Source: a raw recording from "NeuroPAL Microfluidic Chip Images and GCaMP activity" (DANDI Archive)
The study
The collection records young adult C. elegans of a NeuroPAL strain (here OH16230), whose colour code lets neurons be identified in a separate still image, to ask how activity across the identified neurons of the brain represents chemical stimuli. Each worm gets two odours and a salt in turn; the order differs between worms.

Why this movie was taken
It is one recording of many, not chosen for what it shows, and may be uneventful. The worm is semi-immobilized in a microfluidic chip. All neurons carry nuclear GCaMP6s: round spots are nuclei, brighter when calcium rises. Fine specks behind the brain are probably autofluorescent gut granules. Pulses: 2-butanone 19.8-29.8 s, 160 mM NaCl 79.8-89.8 s, 2,3-pentanedione 139.8-149.8 s. One grey panel, a maximum projection of 21 planes 1.5 µm apart, so nuclei at different depths can overlap. Spinning-disk confocal at 4 volumes a second, 3 averaged per frame (about 0.75 s); 240 frames, 0 to 179.2 s, an excerpt of a longer recording. Pixels 0.267 µm; fixed contrast, gamma 0.7; motion and bleaching uncorrected. The view may be rotated or mirrored; no neuron is labelled.

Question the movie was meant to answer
Does the brightness of any head nuclei change during the recording, which ones and when, and is any change timed to a chemical pulse?

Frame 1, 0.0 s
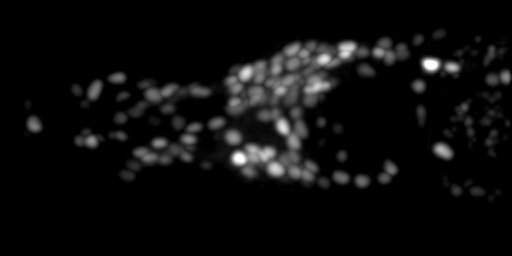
This is the head nervous system of a young adult *C. elegans*, with the nose end to the sparse nuclei and the gut, marked by its granular specks, behind the brain. Because GCaMP6s is confined to nuclei, each spot is one neuron's nucleus, and its brightness follows the calcium that enters when voltage-gated channels open. Scattered anterior nuclei lie ahead of two dense masses of head ganglia, and the dark spaces between them probably hold the pharynx and the neuropil of the nerve ring, where unlabelled processes make their synapses.

In other work, amphid sensory neurons such as AWA, AWC and ASE detect odours and salt through cilia at the nose tip, some responding to onset and others to removal, and pass signals to interneurons and motor neurons that also generate spontaneous activity. The experiment will deliver butanone, then NaCl, then pentanedione, and ask which cells follow each pulse.

At this moment, about 20 s before the first odour, the worm shows its unstimulated state. Most nuclei are dim to moderate, while one in the smaller ganglion mass and one well behind the ganglia are very bright. These may be active cells or simply strong expressers with high resting calcium; one frame cannot separate the two.

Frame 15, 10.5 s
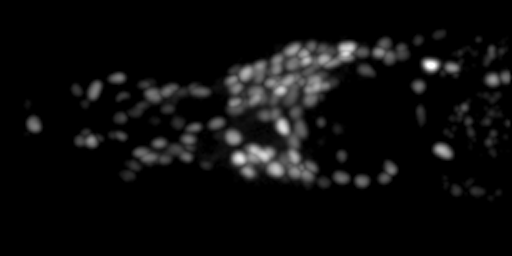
Several neurons change their calcium before any chemical arrives, so the head network is active on its own. At 5-7 s a group of cells spread over both ganglia brightens weakly together and falls back by about 9 s: one at the outer edge and one in the middle of the larger ganglion, two in the smaller one, and one beside the gut granules, which nearly doubles before fading. At the same time the very bright cell at the front of the smaller ganglion leaves saturation, dips, steadies, and then falls further by 10.5 s, so its brightness was at least partly calcium activity and not just strong reporter expression. By 10.5 s the group is rising again.

Other cells follow their own rhythms. A neuron at the smaller ganglion's outer margin doubles and recovers around 5-6 s, and a larger-ganglion cell pulses near 4 and 10 s. A neuron in the chain linking the ganglia dims mostly within the first 3-4 s.

Steady positions and opposite changes argue against bleaching or movement. In other work, interneurons and motor neurons switch together between motor-command states even in restrained worms; the weak joint rise is probably an incomplete switch of this kind, though the cells are unidentified.

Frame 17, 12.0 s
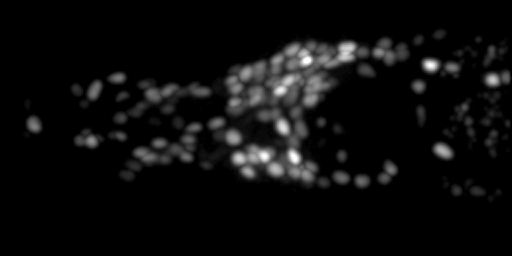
A group of neurons turns on almost together, about 8 s before butanone, so this is internally driven activity and not a response to the odour. Within 1.5 s, calcium climbs at the rear of the smaller ganglion, where one nucleus goes from moderate to near saturation, and along the outer edge of the larger ganglion, where another does the same. Smaller rises accompany them in an elongated nucleus in the middle of the larger ganglion, one at its rear edge and one back beside the gut granules. Most started by 11.2 s and were still climbing at 12.0 s.

Meanwhile the front cell of the smaller ganglion keeps fading, and a few larger-ganglion nuclei dim as their neighbours rise. Stable shapes and positions argue against a depth shift. Joint onset across distant cells suggests shared synaptic or gap-junction drive, probably a motor-command switch; in other work, reversal neurons such as AVA, AVE and RIM rise together like this, but these cells are unidentified.

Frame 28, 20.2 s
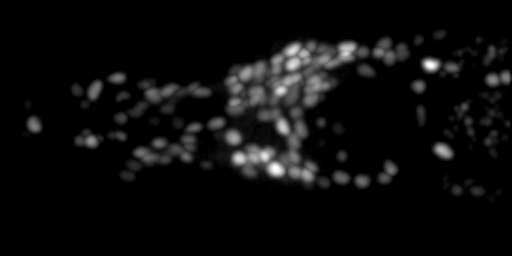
The coactive group stays on for about 7 s, then starts to collapse about a second before butanone is due, so the odour did not begin the fall. The rear smaller-ganglion cell eases slowly from about 15 s; it and the outer-edge cell of the larger ganglion drop sharply from 18.7 s and are near half their peak by 19.5 s. The bright middle cells of both ganglia and one beside the gut follow more slowly. Meanwhile the front smaller-ganglion cell and the isolated neuron behind the brain begin to recover by 19.5 s, so an opposing set was probably already being released from inhibition.

Butanone arrives at 19.8 s. By 20.2 s three other neurons have jumped: one at the outer margin of the smaller ganglion, to saturation, and two adjacent ones near the outer edge of the larger ganglion. They had barely moved while the coactive group was falling at 18.7 s. This abruptness fits a fast reaction to the pulse, through chemosensation or the change of flow, but one onset falling during a state switch cannot exclude a burst that belongs to the switch itself.

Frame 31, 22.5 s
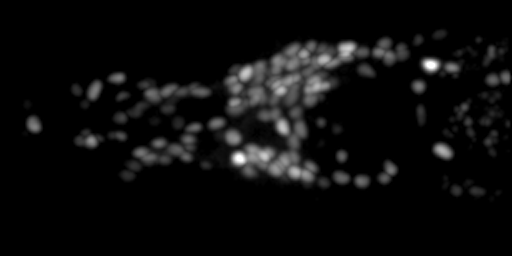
Butanone now sorts neurons into several time courses within 3 s. The three cells that jumped at its arrival fall again at once, and two of them, at the outer margins of the smaller and larger ganglia, sink below their pre-odour level by 22.5 s, so the brief jump turns into a loss of calcium while odour is present. They lie at matching places in the two ganglia and move in step, so they are probably left-right partners.

Other cells turn on. A rear smaller-ganglion neuron starts rising by 21.0 s and is still climbing at 22.5 s, an isolated nucleus just behind that ganglion brightens by 21.7 s, and a faint pair in the anterior clusters, one on each side, gains about a third to two thirds by 21.7 s. These cells were steady beforehand, which makes them candidates for odour responses.

The front smaller-ganglion cell reaches saturation by 21.7 s, with a nucleus at the front of the larger ganglion and one toward its rear outer edge rising too. Because this set began to recover as the coactive state collapsed, its rise probably belongs to the network switch.

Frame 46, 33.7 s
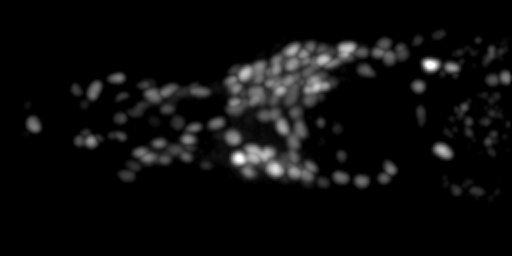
Several neurons hold a response through butanone and reverse around its end, the clearest stimulus-timed change so far. The rear smaller-ganglion neuron that began rising by 21.0 s doubles, stays high through 30.0 s, then loses most of the gain by 31.5 s and is back at its starting level by 33.0 s. The faint anterior pair also stays on for the pulse and is off by about 31 s, while the small isolated nucleus behind the ganglion starts dimming a little earlier, from 28.5 s.

The paired outer neurons do the reverse. They remain well below their pre-odour level during the pulse, begin rising by 30.7 s, and are bright by 33.7 s. Their joint suppression and rebound is a real OFF pattern and not a single drifting cell. In other work, attractive odour lowers calcium in AWC and removal produces a transient increase [PMC3426523], so this pair could be AWC-like or driven by such cells, although the short jump at odour arrival is not explained by that alone, and the identities are a guess.

The front cell stays at or near saturation throughout, so its activity does not end with the odour and fits a persistent network state better.

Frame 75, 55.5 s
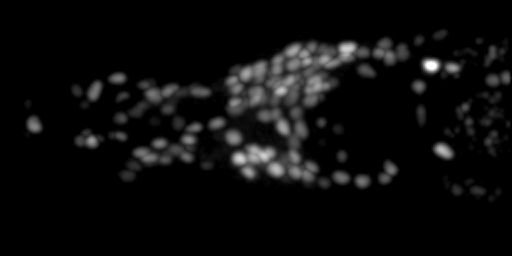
With butanone gone, the post-odour activity rises further and then winds down slowly, with no switch of the coactive group. The outer smaller-ganglion neuron that came on at odour removal stays high through about 41 s, then loses calcium gradually and is only moderately bright by 55.5 s. Its partner near the outer edge of the larger ganglion follows the same course, and the larger-ganglion cell beside that partner also rises and fades. A rise tied to removal and decaying over tens of seconds fits an OFF response, now seen on both sides.

The front cell is out of saturation by 37.5 s and declines slowly, while the cell just behind it rises, peaks near 39-41 s and fades by 51.7 s, in step with a weaker cell near the front of the larger ganglion. A front nucleus and one toward the rear outer edge of the larger ganglion dim, probably as the state that began around 20 s relaxes. Steady nuclei between the ganglia argue against bleaching as the main cause.

By 55.5 s, small rises appear at the smaller ganglion's outer margin, middle and rear. With no pulse due until NaCl at 79.8 s, these are probably intrinsic.

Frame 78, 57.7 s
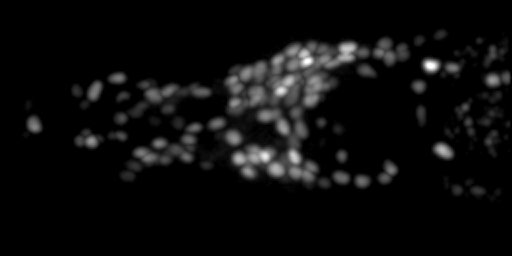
A set of neurons switches on together again, about 28 s after butanone ended and 22 s before NaCl, so this is internally driven activity. Calcium in the outer-edge neuron of the larger ganglion rises first, already clear at 56.2 s and near saturation by 57.7 s. A rear smaller-ganglion neuron, the elongated nucleus in the middle of the larger ganglion, one at its rear edge and one beside the gut granules climb over the same 2 s, and a bright mid-smaller-ganglion cell gains too.

These locations match the group that came on near 12 s, so they are probably the same cells. Its return without an odour strengthens the case for a recurring network state, in which synapses and gap junctions recruit the members together, probably a motor command such as reversal. The front smaller-ganglion cell fades a little further, as it did during the first episode, consistent with its belonging to an opposing state.

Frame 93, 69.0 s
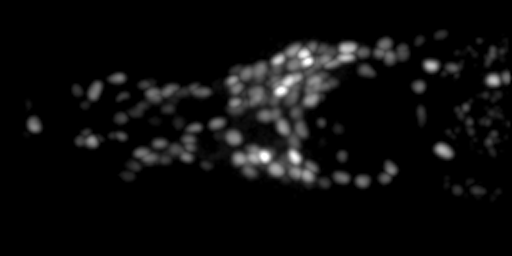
The recurring network state is now sustained rather than brief, and it is still on at 69.0 s, almost 11 s before NaCl, so no stimulus is maintaining it. Its members follow different time courses. The rear smaller-ganglion neuron peaks near 60.0 s and eases only slightly, whereas the mid-smaller-ganglion cell and the elongated mid-larger-ganglion cell keep gaining calcium into saturation. The outer-edge neuron stays high, its neighbours there brighten, and the cell beside the gut builds up by about 65 s. Mutual excitation or gap junctions could hold such a group on, while slow GCaMP6s accumulation adds to the ramp.

Other cells fall meanwhile: the front smaller-ganglion cell and its outer neighbour, a nucleus between the ganglia, and the very bright isolated neuron behind the brain. This strengthens the idea of opposing states, probably through inhibition. The first episode lasted only about 8 s and began to collapse before butanone arrived, so the state can end early without a chemical; spontaneous durations simply vary.

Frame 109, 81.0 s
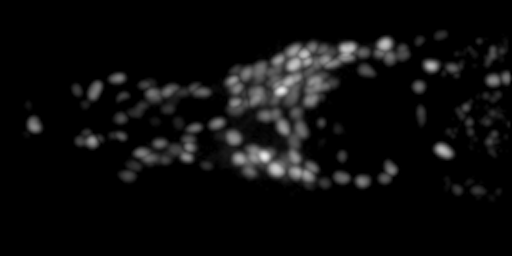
The network state that held since about 57 s ends just as NaCl arrives. Its members stay high through 78.7 s and slip only slightly at 79.5 s; by 81.0 s the rear smaller-ganglion neuron has lost most of its signal, the outer-edge pair and elongated cell in the larger ganglion have fallen, and the mid-smaller-ganglion cell has eased. The neuron beside the gut began fading earlier, after about 71 s, so not every decline follows the salt. Because the first episode began to collapse before butanone, only this ending coincides with a pulse, and chance remains possible.

The three cells that jumped at butanone's arrival jump again at 80.2 s, most strongly the larger-ganglion nucleus near the outer edge and the outer smaller-ganglion cell, and are already falling by 81.0 s. Two sharp jumps with two different chemicals suggest that the burst follows pulse onset, through chemosensation or the shared change of flow, although both also accompanied the end of a coactive state.

A neuron in the chain behind the larger ganglion had been ramping up since about 60-65 s and rises further here, as do two anterior nuclei on a similar slow ramp. They built up during the coactive state, so salt did not start their activity.

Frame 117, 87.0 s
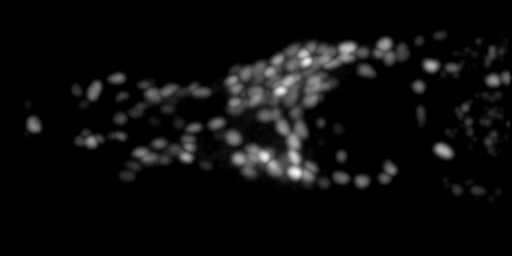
NaCl switches on a set of salt-timed neurons, and the coactive state then starts to come back while the salt is still present. The onset burst has mostly ended by 82.5 s. The rear smaller-ganglion neuron that responded to butanone is rising by 81.0 s, about 1 s after salt arrives, is close to saturation by 85.5 s and stays there.

Calcium surges between 81.7 and 83.2 s in a neuron linking the two ganglia and in a matching pair, one cell in each ganglion, probably left-right partners. The pair gains most and then, like the linking neuron, begins clearing during the pulse. None of the three rose while butanone was present, and the anterior pair that responded to butanone stays silent now. This selectivity points to salt sensing, direct or relayed, and not to flow alone; in other work, ASEL is activated by increases in NaCl [PMC6333676], but these cells are unidentified.

From about 84-85 s the outer-edge larger-ganglion cell and the rear smaller-ganglion partner of the coactive group climb together, with slower gains in the middle cells of both ganglia and beside the gut. The collapse at salt onset was therefore only an interruption of a few seconds.

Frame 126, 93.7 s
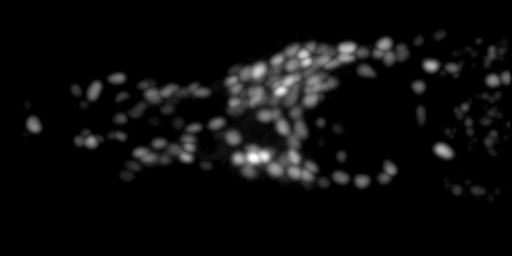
Salt-timed cells switch off and others switch on around the end of NaCl, while the coactive state reaches its peak and starts to fail. The rear smaller-ganglion neuron, at the same place as the butanone ON cell, stays near saturation through 90.0 s, then loses about half its gain by 91.5 s and nearly all by 93.7 s. The matching salt-responsive pair in the two ganglia also drops to baseline by about 92 s, while the linking neuron finishes a decline that began earlier.

In the opposite direction, a mid-smaller-ganglion neuron and a cell near the front of the larger ganglion start rising together at about 91 s; the first saturates by 93.7 s. They are probably left-right partners, and the same sites brightened more slowly after butanone. In other work, ASER is activated by falling salt and excites AIB interneurons [PMC6333676], so a salt-removal relay is possible.

The coactive cells at the rear of the smaller ganglion and outer edge of the larger one peak near 88-91 s and are falling by 93.7 s, while the middle cells still hold. They share the time of salt removal but belong to the recurring network state, so this fall need not be a sensory OFF event.

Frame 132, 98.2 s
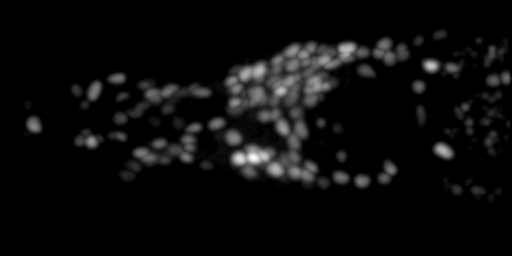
The coactive state that returned during NaCl finishes collapsing, and the opposing set starts to take over, 5-8 s after the salt ended. Two neighbours near the outer edge of the larger ganglion lose calcium within about 2 s, the bright mid-ganglion cell and its adjacent nucleus dim more gradually, and the mid-smaller-ganglion coactive cell falls with them. The rear smaller-ganglion ON cell finishes clearing separately.

The salt-removal pair runs on its own clock. The mid-smaller-ganglion OFF cell stays saturated through 96.7 s and then eases slightly, while its larger-ganglion partner peaks near 96 s and is clearly falling by 98.2 s. The outer pair that rebounded strongly after butanone recovers only modestly here.

In the opposite direction, the front smaller-ganglion cell and a nucleus at the front of the larger ganglion rise late, mostly from about 97.5 s. The same sites rose together as the first coactive episode ended near 20 s. Their return here, after salt removal but right after another coactive collapse, favours a recurring network state over a direct chemical response, though delayed drive from the OFF cells is possible. The handover suggests inhibition between the states.

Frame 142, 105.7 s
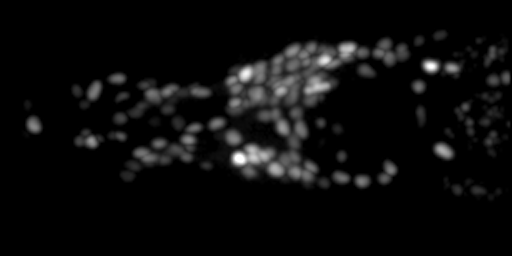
The opposing network state now establishes itself fully, 8-16 s after NaCl ended. The front smaller-ganglion neuron saturates between 98.2 and about 100 s and holds there. The nucleus at the front of the larger ganglion climbs more gradually to near saturation by about 103 s, and another toward its rear outer edge joins by 100.5 s. Cells at the rear inner edge of that ganglion and the very bright isolated neuron behind the brain build up over several seconds.

The first three sites match the set that rose early in butanone, and both the isolated neuron and the front cell fell during the 57-79 s episode. This coordinated return without a stimulus shows that odour is not required and supports a recurring state, probably a forward-command one, though the cells are unidentified. Staggered onsets suggest recruitment through shared excitation, plus release from inhibition.

Meanwhile the mid-smaller-ganglion OFF cell keeps losing calcium, as does the neighbour just behind the front larger-ganglion cell, so the salt-removal activity is not sustaining this state directly.

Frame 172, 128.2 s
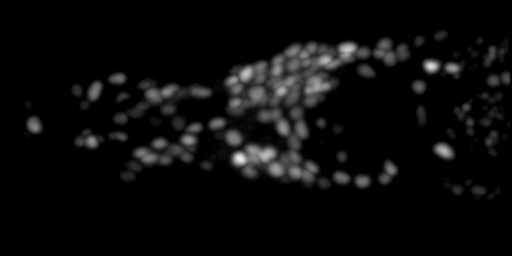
The opposing network state relaxes slowly over these 22 s with no group switch, much as it did after butanone. The front smaller-ganglion neuron stays near saturation to about 120 s, then eases slightly. Its partner at the front of the larger ganglion starts declining sooner, and the one toward the rear outer edge and the isolated neuron behind the brain also dim. Separate time courses, with many neighbours nearly steady, suggest gradually weakening drive or calcium clearance, although bleaching may contribute to such slow falls.

Against this trend, a neuron in the chain linking the ganglia gains calcium from about 113 s, peaks near 121 s and largely clears by 128 s, without recruiting its neighbours. A mid-smaller-ganglion cell brightens modestly while the cell just behind the front one fades, and a nucleus in the outer half of the larger ganglion rises and holds. With no chemical present, these changes are probably intrinsic, so pentanedione will probably meet a brain still partly in this state.

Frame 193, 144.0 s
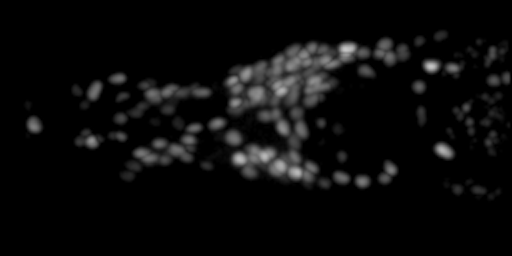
Pentanedione, arriving at 139.8 s in a quiet network, reactivates the cells that follow pulses. From 128 s to about 139 s most neurons barely change, while the front and rear outer-edge cells of the larger ganglion keep losing calcium slowly. At 140.2 s the three onset cells jump once more, weakly, and the outer pair then falls below its earlier level. No coactive state was ending, so this burst follows pulse onset and need not mark a network transition.

The rear smaller-ganglion ON neuron is rising by 141.7 s and clearly bright by 144.0 s. A neighbour partly hidden under the outer cell rises faster, more than doubling by 141.7 s, and the anterior pair brightens over the same period. The neighbour and the anterior pair also rose in butanone but not in NaCl, so they respond to odours and not to pulse flow alone. In contrast, the ON neuron has followed all three chemicals and could still be convergent, or driven by flow.

The front smaller-ganglion neuron keeps high calcium until 141.0 s, then drops by 144.0 s. It was rising when butanone came, so it does not follow pulses in one fixed direction; this fits a state-dependent cell, here perhaps inhibited.

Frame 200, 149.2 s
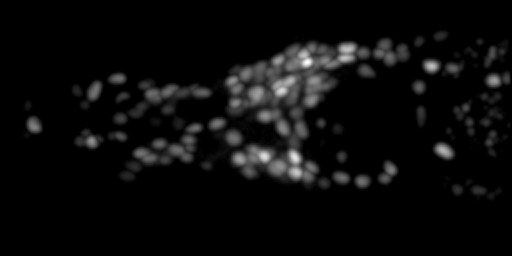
The recurring coactive network state now switches on during pentanedione, about 5 s after the odour arrived. In the larger ganglion, the outer-edge neuron begins to gain calcium at 144.7-145.5 s and is near saturation by 147.7 s. A rear smaller-ganglion neuron follows almost in step, and the elongated mid-larger-ganglion cell, one at that ganglion's rear edge, a mid-smaller-ganglion cell and one beside the gut granules climb more gradually. The front smaller-ganglion cell keeps fading, as in earlier episodes.

These sites match the groups that came on near 12 and 57 s and again during NaCl. Near-synchronous recruitment across both ganglia again suggests shared synaptic or gap-junction drive, probably a reversal-like command. The state also returned 4-5 s into NaCl, a delay much like this one, which fits a slow push from sensory pathways; but two earlier onsets needed no chemical and butanone brought none, so this switch may also be spontaneous.

Of the rear cells that rose at pulse onset, the odour-selective neighbour is already dimming while the ON neuron peaks near 148 s and is only starting to slip, so they probably differ in their inputs or adaptation.

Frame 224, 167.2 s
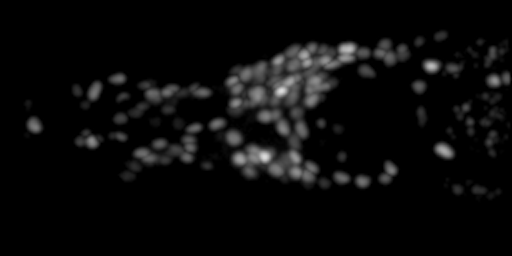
The recurring coactive state outlasts pentanedione by about 16 s, then collapses with no chemical change to trigger it. The rear smaller-ganglion neuron and the outer-edge larger-ganglion cell stay high through 164.2 s, and both lose much of their calcium by 167.2 s. The mid-smaller-ganglion and mid-larger-ganglion cells build to near saturation by about 155-161 s and ease less, while the cells at the larger ganglion's rear edge and beside the gut also dim.

Like the first episode, which began to fail before butanone, this one shows that no pulse onset is needed to end the state. It lasted about 22 s, much like the second episode, so intrinsic fatigue or growing inhibition from the opposing state may suffice. The front smaller-ganglion neuron has recovered only slightly.

Odour removal at 149.8 s has a more local effect. The rear ON neuron is back near its starting level by 152.2 s, and the anterior pair and the odour-selective neighbour switch off over the same 2-3 s, while the coactive group holds. Their timing is therefore separable from that state. No new OFF cell stands out: the outer pair that rebounded strongly after butanone stays low, so its rebound depends on the chemical or on the network state.

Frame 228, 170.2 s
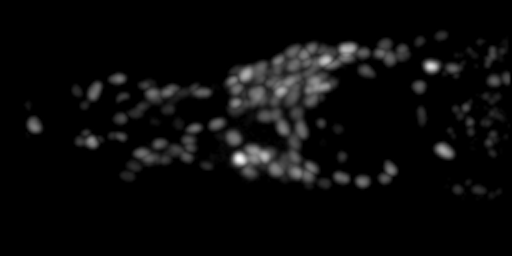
The opposing network state now takes over as the coactive state finishes clearing, about 20 s after pentanedione ended, so no chemical change triggers the handover. Calcium in the front smaller-ganglion neuron climbs steadily from 167.2 s to near saturation by 170.2 s. A nucleus at the front of the larger ganglion and one toward its rear outer edge rise with it, a cell at the rear inner edge follows more weakly, and the isolated neuron behind the brain brightens.

Over the same 3 s, the mid-larger-ganglion, mid-smaller-ganglion and rear smaller-ganglion cells keep fading, as does the cell beside the gut. This seesaw fits mutual inhibition, with the risers probably released as the coactive group loses drive. In other work on restrained worms, AVA backward-command neurons and RME motor neurons show such prolonged, opposite activity [PMC13661047], but these cells are unidentified.

The same sites rose near 20-21 s and after NaCl, each time as a coactive episode ended. Since the first collapse had begun before butanone arrived, that early rise was probably this recurring state, perhaps a forward command, and not an odour response.

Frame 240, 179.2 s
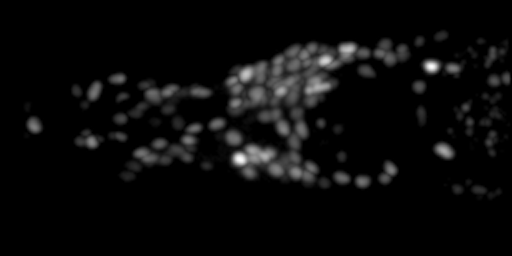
The opposing network state settles into a plateau, 20-29 s after pentanedione ended, with no new group switching. The front smaller-ganglion neuron comes close to saturation by about 171.7 s and holds there, as it did after NaCl. The isolated neuron behind the brain also gains calcium until about 173 s and stays high, and a cell at the rear inner edge of the larger ganglion rises slightly. The front larger-ganglion cell peaks near 173-175 s and then eases a little. Meanwhile the mid-smaller-ganglion and mid-larger-ganglion members of the coactive state keep dimming slowly, which fits residual calcium clearing while inhibition probably keeps them off.

Across the recording, many of the strongest changes follow two alternating, internally sustained states, probably motor commands, that can switch with or without a chemical. Beside them, a smaller set follows the pulses: one rear smaller-ganglion neuron in all three, an anterior pair and another rear cell in the two odours only, a linking neuron and a matched pair in salt only, and three cells that jump briefly at every onset. The selective cells probably report chemistry; for cells that follow every pulse, chemical and flow sensing cannot be separated.

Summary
The worm's head neurons form a recurrently active network with a smaller set of pulse-driven cells beside it. Calcium enters active cells, nuclear GCaMP6s reports it, and shared excitation and mutual inhibition probably move groups of neurons between states. One coactive group, spanning both ganglia, rose weakly at 5-7 s, then was on at about 11-19, 56-80, 85-95 and 145-167 s. An opposing set, led by the front smaller-ganglion neuron, rose as three of these episodes ended, near 20, 98 and 168 s, relaxed over tens of seconds after the first two rises, and was still on at 179 s. In other work on restrained worms, AVA backward-command neurons and RME motor neurons show such prolonged, opposite activity [PMC13661047], but these cells are unidentified. Many members have a closely matching cell in the other ganglion, so the two masses probably hold left-right partners.

The state is largely self-driven: two full onsets came without a chemical, the first collapse began about a second before butanone, and the last came 17 s after pentanedione ended. Only the collapse at NaCl onset coincides with a pulse, and the group returned 4-5 s later.

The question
Yes: many nuclei change, and some changes are timed to pulses. Stable positions and opposite changes in neighbours exclude motion or bleaching as the main cause. One rear smaller-ganglion neuron rose within 1-2 s of butanone, NaCl and pentanedione (by 21.0, 81.0 and 141.7 s) and had lost half or more of its gain by 31.5, 91.5 and 151.5 s; it was otherwise nearly flat. A faint anterior pair and another rear cell rose in both odours and not in NaCl. A neuron linking the ganglia and a matched pair, one in each, surged at 81.7-83.2 s in NaCl only among pulse onsets. Three cells jumped briefly at all three onsets (20.2, 80.2 and 140.2 s, weakest last). Two of them, an outer pair, stayed low during butanone and rebounded from 30.7 s. Another matched pair rose from about 91 s after NaCl. No OFF cell stood out after pentanedione. Chemical-selective cells argue against flow alone, but each chemical was given once and the cells are unidentified.

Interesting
First, the brief onset burst is not simply a marker of state change: it recurred at pentanedione, when no coactive state was ending. In another worm of this collection, given the chemicals in a different order, a cell at a similar place also jumped at every onset and then sank. Recurrence is clear, cause uncertain; flow or a shared sensory relay could produce it. Buffer-only switches would separate these.

Second, the odour-selective anterior pair stayed silent in salt. In that second worm an anterior cell likewise rose in both odours and not in salt, although salt came last there. Chemical selectivity is therefore fairly likely; identity is open. NeuroPAL identification and repeated pulses would test it.

Third, the coactive state came on 4-5 s into both NaCl and pentanedione, but not in butanone, when it had just ended. Sensory drive may trigger it only when the network is ready. Confidence is low with three pulses; many randomly timed pulses would test this.

